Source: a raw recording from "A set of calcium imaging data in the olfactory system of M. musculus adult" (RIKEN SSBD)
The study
Two-photon GCaMP imaging in adult mice of olfactory sensory neurons, their axon terminals in olfactory bulb glomeruli, and mitral/tufted (M/T) cells. The collection compares activity during nasal airflow (natural breathing, artificial sniffing or continuous flow) and during odors at several dilutions.

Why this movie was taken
It is one of a series of short scans of the dorsal bulb in a living, anesthetized mouse, recording ongoing activity of GCaMP3-labelled M/T cell dendrites in glomeruli. No odor is listed; the airflow condition and sniff times are unknown. Both panels show the same 509 x 56 µm strip (0.66 µm per pixel, enlarged 3x). Top: fluorescence in gray, lightly smoothed. Bottom: dF/F against the mean of the whole movie, 5 µm blur: black no change, red +12%, yellow +32%, white +60% or more, blue -10%, cyan -20%. There is no pre-stimulus baseline, so colours mean above or below the movie's own average. 120 frames, 0.061 s apart, 0.0 to 7.3 s. A single strip, with no motion or bleaching correction, so drift, bleaching and noise can also produce colour.

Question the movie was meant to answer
With no odor listed, does calcium in M/T dendrites change over these seconds, and if so where, when, and together or separately across the strip?

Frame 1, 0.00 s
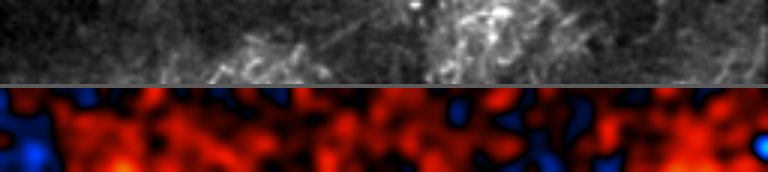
Mitral and tufted cells, the output neurons of the olfactory bulb, branch their apical dendrites into tufts inside glomeruli, where each tuft receives glutamate from sensory axons that share one odorant receptor. Spikes and synaptic input open calcium channels and NMDA receptors in these dendrites, and GCaMP3 brightens as it binds the calcium. Periglomerular and short-axon cells restrain this excitation. In other work, nasal airflow alone can drive sensory neurons, partly by mechanical stimulation, so M/T calcium may rise and fall with breathing without added odor (PMC7378796). This scan tests whether such ongoing activity occurs here and whether neighbouring glomeruli share it.

The strip cuts through two dense dendritic tufts, probably separate glomeruli, one larger and brighter than the other; thin processes, probably dendrites, cross the dimmer neuropil between them. Brightness at rest partly reflects GCaMP3 expression and focus, so the brighter tuft need not be more active, and the dim neuropil may hold sparsely labelled glomeruli. Calcium signal at this moment is modestly above the movie's average, by roughly 5%, across much of the strip, including neuropil outside the tufts, while part of the larger tuft and both extreme ends sit near or below average. This may be the tail or start of a shared, weak activation, but a single noisy frame cannot separate that from later bleaching or drift.

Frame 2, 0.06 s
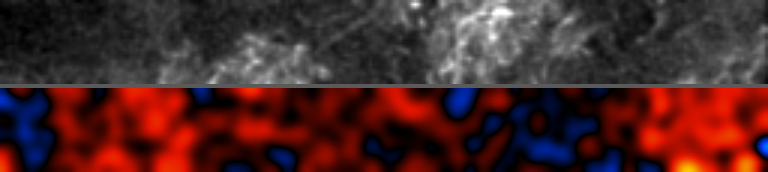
The M/T dendrites keep much the same calcium pattern over this interval, so at least part of it outlasts single-frame noise. The larger tuft, mainly the side away from the smaller one, stays near or slightly below its average, while the dimmer neuropil on both flanks stays above. Beyond the larger tuft, the excess grows from about 6% to 10%, with small patches near 30% at the strip's edge; outside the smaller tuft it edges up from about 5% to 7%. The smaller tuft shows no matching rise.

This could be the start of a calcium rise in dendrites of one or more dimly labelled glomeruli, driven by their own sensory input. GCaMP3 responds over roughly a hundred milliseconds or more, so a lasting rise should keep building or persist over the next few frames. The step is still close to frame-to-frame flicker, and in dim tissue a few photons or a slight focus shift make a large percentage change.

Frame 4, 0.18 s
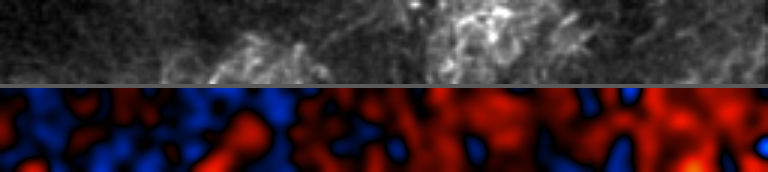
Calcium signal no longer looks shared across the strip, as it did at the start. In the dim neuropil outside the smaller tuft, it weakens over two successive frames, from about 7% above average to slightly below it. Beyond the larger tuft, dendrites and neuropil also slip, from about 10% to 6%, but stay clearly above average. That excess persists but does not build, which weakens my earlier suggestion that a rise was starting there; a brief pulse riding on a lingering elevation or a slow drift fits better.

The two flanks therefore fall together, as they would if a weak, shared sensory input were waning. GCaMP3 usually takes several hundred milliseconds to lose its signal, so noise or a small focus change may steepen the fall, but a swing of a few percent needs only partial decay from an already raised level. The larger tuft does the opposite, moving from mixed to slightly above average in the last frame, and a narrow patch brightens along processes of the smaller tuft. With one frame of evidence, neither gain can yet be told from noise or tissue movement.

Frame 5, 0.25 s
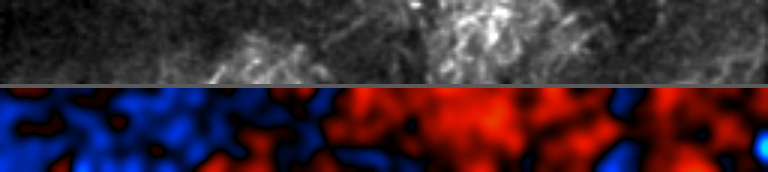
Calcium in the larger tuft appears to be rising as a unit: after the partial gain in the last frame, most of its dendrites are now above average, by about 7% overall and up to 15% locally, and the excess extends into the adjoining oblique lobe on its far side and weakly toward the smaller tuft. A build over two frames across a bright, densely labelled tuft is harder to blame on photon noise and fits the rise time of GCaMP3. Sensory axons may be exciting the M/T dendrites of this glomerulus together, with the neighbouring gain coming from their processes or from out-of-focus light.

The smaller tuft does not join in. Its bright patch from the last frame has mostly faded, so that was probably flicker or movement, and the neuropil outside it is now about 4% below average. Beyond the larger tuft, the older excess thins to about 4%. The flanks are thus falling while the larger tuft rises. Separate glomerular inputs could explain this split, but so could a slight tilt in focus, which would brighten one side and dim the other.

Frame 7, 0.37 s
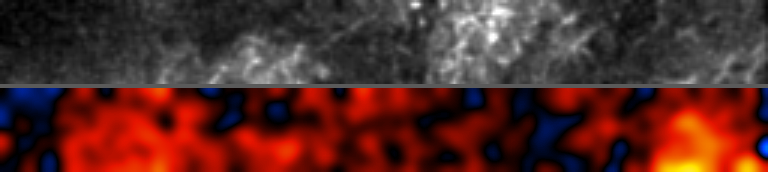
Dendrites in the dim neuropil on both flanks are probably gaining calcium together. Beyond the larger tuft, the excess builds over two successive frames from about 4% to 12% above average, strongest at the strip's edge, where patches exceed 30%. At the opposite side, the neuropil outside the smaller tuft climbs stepwise from about 4% below average to 9% above, and the smaller tuft gains about 5%. Two regions more than 200 µm apart rise in step, as expected if one timed sensory drive, such as airflow, reaches several glomeruli. This revives my first suggestion of a rise at the far edge, now as part of a wider pulse.

The larger tuft does not follow; over the same two frames it falls from about 7% to 2%. That is quick for GCaMP3 and may be partly noise, so the rise seen there was either brief or smaller than it looked. Because this tuft lies between the two rising flanks, a simple tilt of the tissue would not explain the pattern well, though a change in focus is not excluded.

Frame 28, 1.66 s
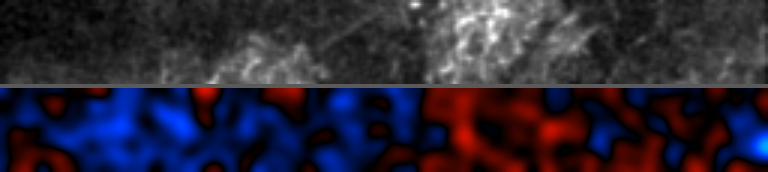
M/T dendrites in several regions pulse in a regular rhythm of about 2.8 per second, plausible for breathing. Since the last note, the neuropil outside the smaller tuft has peaked about every 0.35 s, at 4-9% above average, and dipped 2-4% below between peaks; the neuropil beyond the larger tuft peaks within one frame of it. The smaller tuft and the neuropil between the tufts carry weaker copies. Both flanks are now in a trough. Beyond the larger tuft the pulses ride on a level that sinks from about 8% toward average, which could be waning input, bleaching or drift.

The larger tuft does not share the pulses. It stays near or slightly below average through three of them, then climbs to about 4% around 1.6 s and holds for several frames, so its gain as the flanks fade is not a counter-swing.

The pulse is strongest in a dim domain about 90 µm wide with abrupt borders, the size of a glomerulus, and weakest in the sharp-edged larger tuft, where a focus change should show best. Lateral movement of the tufts is only about 0.1 µm. Sniff-locked input to some glomeruli but not others is therefore the better reading; unmeasured axial motion could still add to it.

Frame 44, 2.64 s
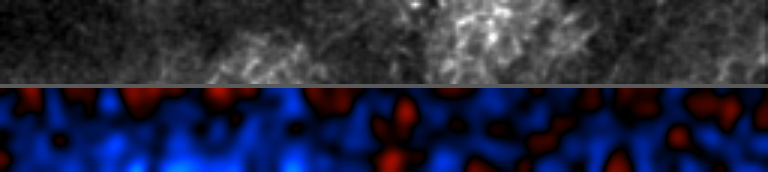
The larger tuft's M/T dendrites hold their calcium high for most of a second. The rise that began near 1.5 s continues, reaches about 8% above average at 2.15 s (up to 17% locally), and then fades over four frames, to about 5%, 2% and just below average by 2.4 s. It fills the tuft and stops sharply at the border facing the smaller tuft, so one glomerulus seems to be excited as a unit, probably by its own sensory axons or by a burst of its M/T cells. Build-up and decay over several frames suit GCaMP3. The oblique lobe on the tuft's far side was raised early in this interval but fell back by 2.0 s, so it may be a partly separate unit.

The flanks keep their own time. They pulse together near 1.8, 2.15 and 2.5 s, and fall to 3-8% below average between pulses, both while the larger tuft is high and after it has faded. This independence argues against tissue rocking through focus as the single cause, because a tilt should tie the regions together. The flanks drop again in the last frame, leaving most of the strip, including the smaller tuft, slightly low.

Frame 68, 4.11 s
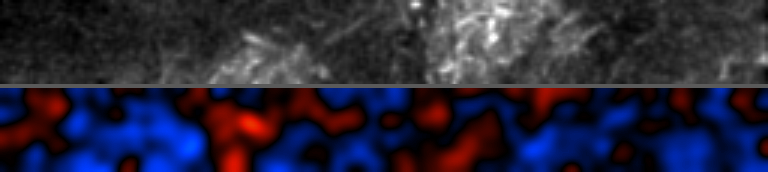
M/T dendrites now give three local calcium transients, each confined to its own structure. First, a spot-like process at the edge of the smaller tuft climbs from near average at 3.0 s to about 24% above at 3.25 s, stays at 11-19% until about 3.75 s and fades by 4.05 s. Next, the oblique lobe on the far side of the larger tuft, with nearby dendrites, rises over three frames to about 17% at 3.6 s and is back near average in about five frames, while the main tuft stays near or below average. Last, the smaller tuft gains about 5% near 3.9-4.05 s, with an oblique process at its edge reaching about 19%, and that patch remains raised in the last frame.

Rises over two to four frames and slower or similar decays suit GCaMP3. The separate times suggest that single branches or subglomerular clusters fire on their own, perhaps from spontaneous M/T spiking. The oblique process also becomes distinct as it peaks, so movement into focus may contribute to that one.

Beneath these events, the flanks pulse together every 0.35 s as before, between about 7% below and 5% above average; beyond the larger tuft the pulses are weaker.

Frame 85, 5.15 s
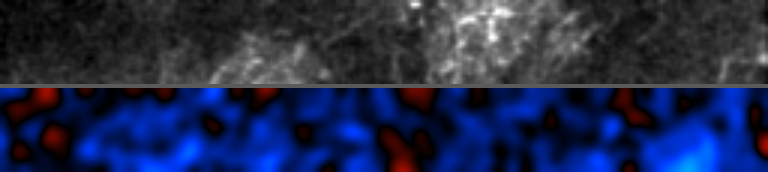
The smaller tuft's M/T dendrites have not kept their gain: after one more rise to about 5% near 4.25 s, the tuft and its oblique process return to average by 4.4 s. The process was thus raised for about 0.4 s, as a brief calcium transient would be; a short passage through focus could look similar.

The larger tuft then becomes active again. From 4.45 to 4.8 s its dendrites hold about 4-5% above average, and its oblique lobe peaks at about 10% as the main tuft begins to fade, outlasting it by a frame or two. This repeats the earlier pattern, in which the tuft is raised as a unit and the lobe follows a partly separate course.

The flanks continue their 0.35 s pulses, near 4.3, 4.65 and 5.0 s. At 4.6-4.7 s the neuropil outside the smaller tuft is about 5% high while the larger tuft is also high, so the two are independent rather than alternating. The neuropil beyond the larger tuft still joins each upswing, climbing from about 7% below average to 1% below at 5.0 s, but its baseline is now low. Processes at the strip's far edge have changed outline since the start, so slow tissue drift probably explains part of that loss, with waning input still possible.

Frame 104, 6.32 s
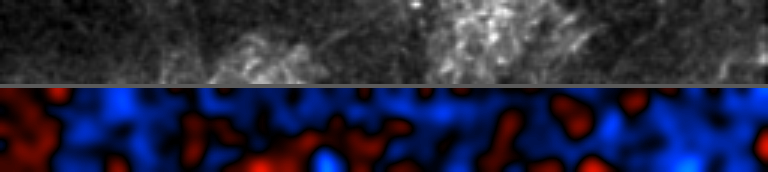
Calcium in the larger tuft falls to its lowest level so far: about 5% below average at 5.2-5.3 s and 7% below at 5.4 s, across most of its dendrites, before returning to average within two frames. The dip ends sharply at the tuft's border and leaves the smaller tuft and the neuropil between them slightly raised. A pause in this glomerulus's input or firing, or inhibition from local interneurons, could cause it, though the fast recovery leaves room for movement. The oblique lobe gains briefly, to about 6-7%, near 5.5 and 5.95 s while the main tuft does no more than return to average.

The flanks pulse on, near 5.3, 5.7, 6.0 s and now starting again. Outside the smaller tuft each cycle swings between about 3-8% below average and up to 5% above, with the smaller tuft and the gap between tufts weakly in step. This steady timing fits sniff-locked drive.

The neuropil beyond the larger tuft stays mostly 1-6% below average but keeps a small pulse, so its deficit is no longer deepening. A bright point at the strip's extreme edge has meanwhile become stronger than before. Paired loss and gain among neighbouring processes points to slow drift more than to waning input.

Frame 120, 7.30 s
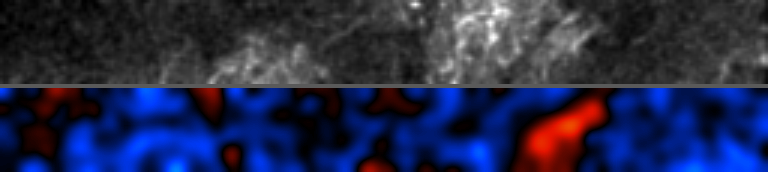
The oblique lobe on the far side of the larger tuft is active again, in another local calcium rise. It goes from about 7% below average at 7.0 s to 3% above at 7.1 s and about 13% one frame later, and holds 13-15% for three frames until the recording ends. Its processes brighten along the lobe's own outline, while the main part of the tuft stays about 2-6% below average. The build over three to four frames suits GCaMP3, and the shape matches the transients this lobe gave near 3.6 and 4.8 s, both of which decayed within a few frames. Sensory input may be exciting a separate small glomerulus, or one M/T cell may be firing into its own branch. Repetition in the same outline at irregular intervals makes that more likely than chance focus changes.

The neuropil outside the smaller tuft keeps its rhythm, with pulses near 6.4, 6.75 and 7.1 s, the second shared with the smaller tuft and the neuropil between the tufts. The lobe climbs as the last pulse fades, but it has no steady rhythm of its own, so breathing motion is unlikely to be the whole cause. The movie ends before this rise decays.

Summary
Mitral and tufted cells extend dendritic tufts into glomeruli, where axons of sensory neurons sharing one odorant receptor excite them and local interneurons restrain them. GCaMP3 reports the resulting calcium. In other work, airflow alone locks this circuit to breathing (PMC7378796), and inhaled clean air drives only a minority of M/T cells (PMC6597857).

Here, two kinds of change overlapped. The dim neuropil outside the smaller tuft pulsed every 0.35 s (about 2.8 per second) from start to end, mostly within 5-9% of average. The neuropil beyond the larger tuft pulsed in step, and the smaller tuft and the gap between tufts more weakly. The larger tuft did not share the rhythm. It rose and fell slowly, most clearly from 1.5 to 2.3 s (peak about 8%) and from 4.45 to 4.8 s, with a dip near 5.4 s. Smaller structures gave brief transients: a spot at the edge of the smaller tuft (about 24% at 3.25 s), an oblique process there (about 19% at 4.05 s) and a lobe beside the larger tuft (10-17% near 3.6, 4.8 and 7.2 s). Neuropil beyond the larger tuft sank from above to below average.

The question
Yes, signal changes without a listed odor, both together and separately. The rhythm is shared by regions hundreds of micrometres apart, as at 0.37 s, when both flanks are high, and it is nearly absent from the larger tuft between them. The larger tuft and its lobe act on their own: at 2.27 s only the larger tuft is high, and at 3.6 and 7.30 s the lobe rises without the main tuft. The rhythm's sharp, glomerulus-sized border and lateral tissue movement of only about 0.1 µm favour calcium over motion for much of this. Axial motion was not measured, and without airflow timing the rhythm cannot be tied to sniffing directly.

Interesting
1. Some regions pulse at about 2.8 per second while a bright tuft between them does not. Sniff-locked input to particular glomeruli would do this, and other scans of the series show a similar rate confined to parts of the strip. I am very sure of the rhythm and moderately sure that much of it is calcium. Recording respiration, imaging a calcium-insensitive red marker, and blocking the nostril while breathing continues through a tracheal tube would test this.

2. The larger tuft rises for 0.3-0.8 s, and its oblique lobe fires at other times within its own outline. The lobe could be a separate small glomerulus or one M/T cell's branch. I am fairly confident that these are local calcium events, because they repeat, fill anatomical outlines and build over several frames. Single-cell labelling and longer recordings would show which cells are involved.

3. Neuropil beyond the larger tuft loses signal and its pulses shrink by about 40%. This could mean waning input, but processes there change outline and a point at the strip's edge brightens as its neighbours dim, so slow drift is more likely. Repeated scans with controlled airflow steps and a reference fluorophore would separate the two.

